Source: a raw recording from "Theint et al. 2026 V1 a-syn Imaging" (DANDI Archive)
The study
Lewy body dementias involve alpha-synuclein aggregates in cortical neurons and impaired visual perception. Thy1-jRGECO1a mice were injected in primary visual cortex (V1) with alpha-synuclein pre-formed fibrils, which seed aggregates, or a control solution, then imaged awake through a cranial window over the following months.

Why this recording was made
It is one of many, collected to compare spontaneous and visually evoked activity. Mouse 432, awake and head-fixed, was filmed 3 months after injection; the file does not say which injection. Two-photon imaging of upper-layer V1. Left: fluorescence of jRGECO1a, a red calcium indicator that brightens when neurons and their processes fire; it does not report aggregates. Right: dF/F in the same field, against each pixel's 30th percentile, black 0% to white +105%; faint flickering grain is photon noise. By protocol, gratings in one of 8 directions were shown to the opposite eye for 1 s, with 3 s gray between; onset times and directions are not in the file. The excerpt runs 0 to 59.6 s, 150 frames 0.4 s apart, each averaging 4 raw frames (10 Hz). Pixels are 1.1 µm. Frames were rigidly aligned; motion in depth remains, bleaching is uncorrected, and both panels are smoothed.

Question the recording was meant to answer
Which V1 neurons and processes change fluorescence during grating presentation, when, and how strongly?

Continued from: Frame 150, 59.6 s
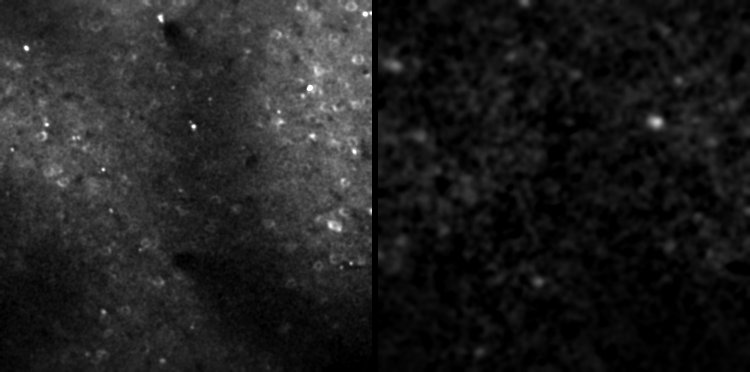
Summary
Upper-layer V1 neurons, probably mostly pyramidal cells, report firing through jRGECO1a as calcium enters during spikes and then clears. Neuropil reports pooled activity of axons and dendrites. Over the minute, most cells stayed quiet while small, changing ensembles fired, usually for 0.4 to 1.5 s. Shared episodes recurred every 4 s through the whole minute (0.4, 4, 8, 12, 16, 20, 24, 32, 36, 40, 44, 51.6, 56 and 59.6 s), often with neuropil raised most on the lower right; those at 28 and 48 s were weak. Other neuropil rises fell off this beat, as at 5.6, 30.8, 42.8 and 50.0 s.

One left-side cell recurred most strongly, often with an elongated central body (8.0, 20.0, 24.4, 36.0, 40.0 s). Other cells burst between episodes, including one below the upper vessel at 22.0, 25.2, 38.0 and 41.6 s. Shared signal often collapsed within 0.4 to 0.8 s (0.8, 12.8, 20.8, 24.8, 32.8, 36.8 s). The end of input and this indicator's fast decay, halving in 0.1 to 0.2 s under anaesthesia [PMC6181368], can explain most of that. Tissue movement is evident near 7.6 to 8.8 s and 42.4 s.

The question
Largely. The movie shows which cells changed, when and roughly how strongly, and timing ties the shared episodes to the gratings, but not to particular directions. The 4 s rhythm is absent from this mouse's 3-month recording in front of a black screen. The strongest cells, at the +105% display limit, were the left cell (8.0, 12.0, 24.4, 27.2, 36.0, 40.0 s), the cell below the upper vessel (22.0, 38.0 s), a lower-left soma (33.2 s) and right-side somata (30.4, 44.0, 51.6 s). The elongated body reached about 95%. Neuropil changed by about 7 to 15% at the clear peaks, most at 12.0, 8.0 and 44.0 s. The left cell and elongated body joined most episodes, so they are probably broadly tuned. Arousal and stimulus-timed movement may still add to the rhythm. Onset times, directions and repeated trials are needed. One animal with unknown injection says nothing about alpha-synuclein's effect.

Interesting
First, ensembles repeat after 32 s, the length of eight 4 s trials. Across about 90 cells, the pattern of activity in an episode resembles the one eight trials later (mean correlation 0.3, positive in all seven pairs, p below 0.001 by shuffling) and none of the other intervals checked, up to 48 s. The same leader fires at 19.6 and 51.6 s, and the same lower-edge cells at 0 and 32 s. Another mouse viewing gratings shows the same repeat, and this mouse's black-screen recording does not. A fixed order of eight directions is the likely cause; movement alone would not readily recall particular cells. Confidence is moderate to high. Test against the stimulus log.

Second, the left cell and elongated body often fired together, but not at 44.0, 52.0 or 56.0 s. Shared tuning or common modulation could explain this. Co-firing is fairly certain, its cause is not. Measure tuning and noise correlations, with pupil and running recorded.

Third, signal collapses recur at one phase of the cycle, suggesting withdrawn input, suppression or stimulus-timed movement. Resting rings show little consistent change at that phase, which argues against depth movement as the main cause. The recurrence is fairly certain, its cause is not. Image an activity-independent fluorophore alongside jRGECO1a and track depth.

